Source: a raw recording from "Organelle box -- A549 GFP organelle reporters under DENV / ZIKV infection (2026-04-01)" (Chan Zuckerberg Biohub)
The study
Live A549 human lung adenocarcinoma cells, each well carrying one GFP-tagged organelle marker (SEC61B, TOMM20, EEA1 or CLTA), were imaged in 3D by spinning-disk confocal every 6 h. Two replicate wells each were uninfected, dengue-infected or Zika-infected. The collection allows organelle appearance to be compared across these conditions.

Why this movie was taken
It is one of 18 dengue fields for SEC61B (wells A3, A4), here well A3; it was not chosen for what it shows. Left: GFP-SEC61B, marking endoplasmic reticulum, as a maximum projection that may not span the full cell depth, shown with gamma 0.7 and fixed contrast; the brightest parts can saturate. Right: label-free phase, one plane, reconstructed from brightfield. 0.352 µm per pixel. Only 4 frames, at 0, 6, 12 and 18 h after the first; filming began a few hours after virus was added, dose not given. No channel reports which cells are infected, and cells can move, divide or detach unseen between frames. Bleaching, drift and focus are uncorrected.

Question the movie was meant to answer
In a dengue-exposed well, do the SEC61B signal, cell shape or cell number change over 18 h, and would any change differ from uninfected fields?

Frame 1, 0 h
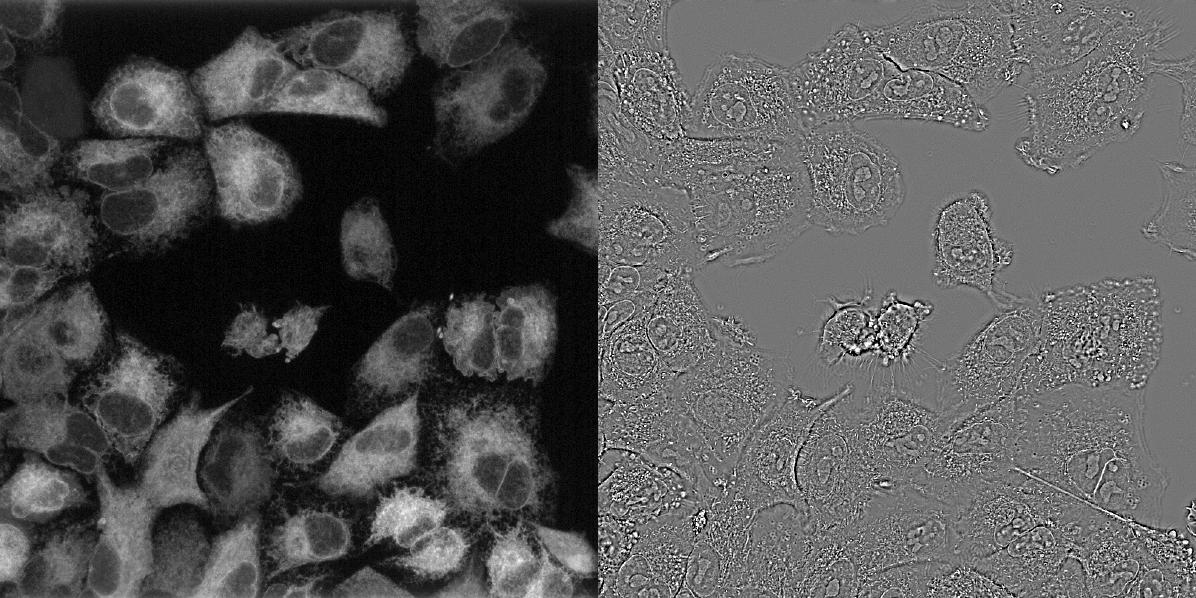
These A549 lung epithelial cells carry GFP on SEC61B, a subunit of the Sec61 channel that passes newly made proteins into or across the ER membrane. One continuous ER system accounts for the marked nuclear rims, the dense sheets around the nuclei and the lacy network reaching into thin, spread edges. Dengue depends on this organelle: in other work, its polyprotein is made and inserted at ER membranes, which the virus then remodels into replication compartments. The experiment asks whether that demand becomes visible as altered ER, cell shape or cell number.

At this first time point, a few hours after exposure, most cells look attached and organized. Phase shows nucleoli and broad lamellae at the border of a cell-free gap, while the ER remains reticular with clear nuclear envelopes. SEC61B brightness already differs between neighbours, probably through reporter expression and cell thickness, so brightness alone cannot identify infection.

Two small, contracted cells in the gap are anchored by fine retraction fibres. They could be daughters respreading after division or stressed cells losing adhesion; their ER still holds GFP, and one frame cannot decide. Nearby, two cells abut along a ragged border with their nuclei pressed against it, perhaps after a recent division. Uninfected fields look much the same at this time, with reticular ER and some lobed nuclei, so nothing here can yet be assigned to dengue.

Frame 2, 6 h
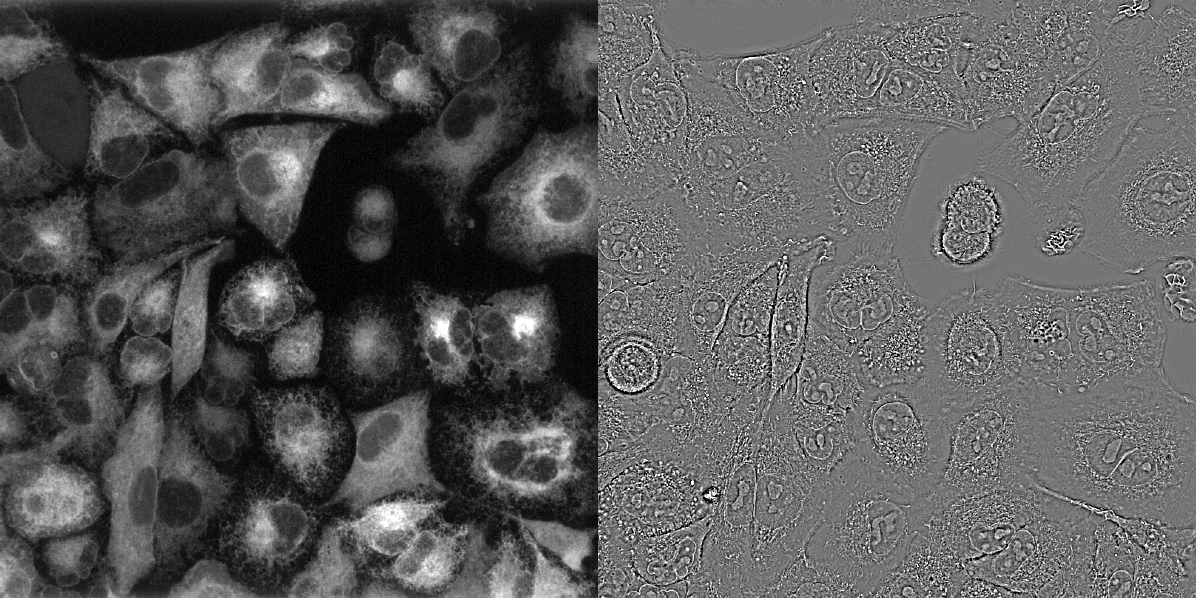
Several cells have gathered their ER beside the nucleus within 6 h, while neighbours keep an even network. Eleven SEC61B masses now exceed three times the local mean, against none at 0 h. In the closely apposed pair, each cell has a compact mass against its lobed or multiple nuclear profiles, and a large cell with paired nuclear profiles has dense ER caging them. Flaviviruses including dengue concentrate ER into perinuclear replication compartments in other work (PMC10754076). Early remodelling is therefore a likely reading: uninfected fields, even nearly as crowded ones, hold no more than three such masses. Lobed nuclei are not a sign by themselves, because uninfected cells have them too.

The layer otherwise looks viable: cells have spread or migrated into much of the gap, raising ER-covered area from about 65% to 82%. Two attached cells now lie where the contracted pair was, so that pair probably respread rather than died. One has a cleft or paired nucleus with ER gathered over it; its small neighbour shows no nucleus in either channel. An unequal division could have left both nuclei in one cell. A rounded doublet in the remaining gap is probably finishing division, perhaps of the lone cell seen there before, and a smoothly rounded cell within the dense layer may be in mitosis.

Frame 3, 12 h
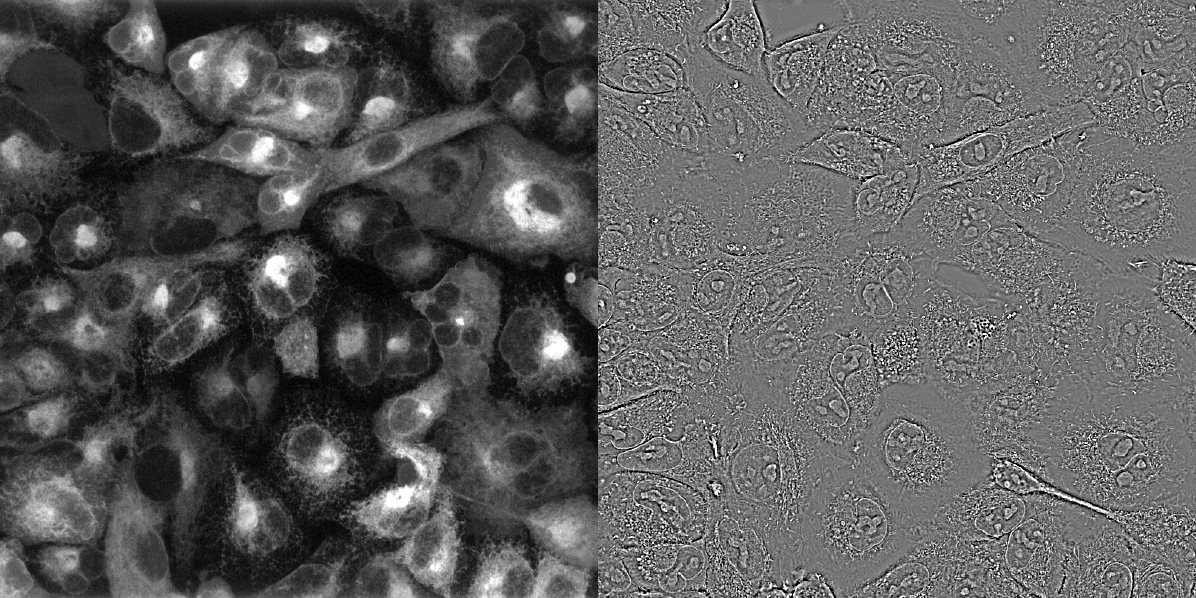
The ER is now concentrating beside the nucleus in many cells across the field, no longer in just a few: masses above three times the local mean rise from 11 to 28. They often nest in the hollow of a bent or lobed nucleus, some with a hollow core, while peripheral network persists around many of them. This strengthens the remodelling reading. In other work, Zika and dengue condense the ER into compact, often ring-shaped bodies, and with Zika the nucleus becomes concave beside them (PMC8699624). Crowding alone is a poor explanation, because an uninfected field with 79% coverage has almost no such masses while a second dengue well at the same coverage has many. Uninfected cells do often hold loose ER in a nuclear hollow, so the distinctive change is compaction.

ER-bearing regions keep nearly the same mean SEC61B while their median falls and their brightest parts rise. That favours redistribution over a large gain, although a maximum projection with some saturation cannot give total ER.

Some neighbours keep even ER, as uneven infection would predict. The large cell whose ER caged its nuclei has become diffuse, so gathering can reverse or change form. Another cell has several nuclear profiles around a small SEC61B focus, suggesting multinucleation or a strongly lobed nucleus.

The layer shows no obvious net loss. Cells have nearly closed the gap, and two spread cells near the former rounded doublet are probably its daughters, supporting completed division. ER remodelling is outpacing any visible cell death.

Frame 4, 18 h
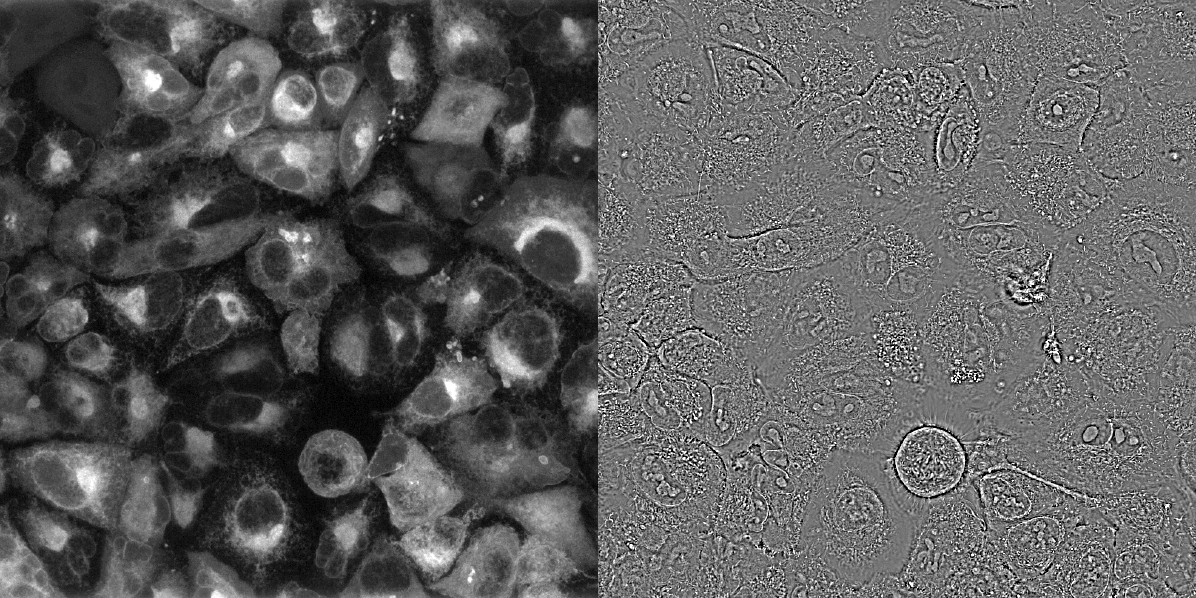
The ER has stayed gathered beside the nucleus in many cells, with 26 strong masses against 28 at 12 h, and in some it now moulds to the nuclear surface. In the large cell, the broad SEC61B mass has become a sharp crescent around one side of the nucleus; a nearby cell shows a wider crescent, and another holds a ring. Persistence argues against a brief fluctuation, and uninfected fields still show at most three such masses, so dengue replication zones are the likeliest cause, though no viral signal confirms it. The masses still change form: a central cell with paired nuclear profiles, which held one large mass before, now has several small foci and smoother ER throughout. Peaks are less saturated; uninfected fields keep their brightness, so bleaching is an unlikely reason, but focus or dispersal could contribute.

One spread cell with perinuclear ER has probably rounded into mitosis: its successor, about 24 µm wide, is smooth and tethered by retraction fibres. SEC61B fills its cytoplasm around a dark central patch, where chromosomes would lie, with no nuclear rim or compact mass. If so, gathered ER does not block division entry and disperses for it.

Shrunken, irregular remnants carrying SEC61B fragments lie near where the multinucleate cell sat, a hint of death somewhere nearby. That cell is not recognizable, but a cell with a lobed nucleus and one SEC61B focus lies close and could be it. The layer remains dense, so any loss is limited.

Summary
These A549 cells share one basic arrangement: a continuous ER wraps the nucleus and extends through the cytoplasm, with Sec61 handling new proteins. Dengue is known to use the same membranes for making its polyprotein and replicating its genome. At 0 h, most cells held an even ER network with clear nuclear rims, and a cell-free gap crossed the layer. By 6 h, some had concentrated SEC61B beside the nucleus while cells spread into the gap. By 12 h, compact masses were common, often in nuclear hollows, and the gap was nearly closed. At 18 h the pattern remained common, with crescents moulded to some nuclei and an occasional ring. It does not last unchanged in every cell: the large cell whose ER caged its nuclei at 6 h was diffuse by 12 h, and a central cell's single mass gave way to small foci by 18 h. Growth probably continued, with a rounded doublet at 6 h and mitotic-looking cells at 6 and 18 h. Possible death was limited to a few remnants at 18 h.

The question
SEC61B distribution changed, and the change differs from uninfected fields. Masses above three times the local mean went from 0 to 11, 28 and 26 at 0, 6, 12 and 18 h. A second field of this well and one of the other dengue well rose to 38 and 37 at 12 h, while three uninfected fields from two wells never exceeded three. Crowding does not explain it: at 79% coverage, an uninfected field had one mass and a dengue field 37. Mean SEC61B over covered area stayed nearly constant, favouring redistribution, but maximum projection and saturation prevent measuring total ER. Cell shape is less telling, because lobed nuclei with loose ER in the hollow are common in uninfected cells. Cells increased from roughly 50 to 70 by eye, and coverage from 65% to 91%; uninfected coverage rose too, so no net loss is seen, though migration contributes. Dengue exposure is therefore associated with ER compaction, but no signal shows which cells are infected, and there are only two wells per condition. In one astrocytoma line, mature dengue ER bodies took 48 h (PMC8699624), so the earlier onset here deserves a check against viral markers.

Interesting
1. Compact ER masses sit in bent nuclei, clearest at 12 h and as a crescent at 18 h. In other work, nuclei become concave beside Zika ER bodies (PMC8699624), but lobed nuclei occur without masses in uninfected fields and at 0 h here, so a mass may often fill a hollow that came first. Moderate confidence in the association, low in its cause. Test with frequent 3D imaging of a nuclear marker, microtubules and viral double-stranded RNA.

2. Several bright SEC61B foci replace one mass in a central cell between 12 and 18 h, as the rest of its ER turns smoother. They could be ER whorls, ER being degraded by autophagy, or remnants of a dispersing mass. Moderate confidence that it is the same cell, low in the cause. Test with correlative electron microscopy and LC3 or lysosome markers.

3. A rounded, mitotic-looking cell at 18 h sits beside the 12 h position of a cell with a hollow perinuclear mass, and has no mass itself. Infected cells may disperse gathered ER and divide, or an uninfected neighbour may be the one dividing. Moderate confidence in mitosis, low in its infection status. Test with a live infection reporter and DNA label, imaged every few minutes.

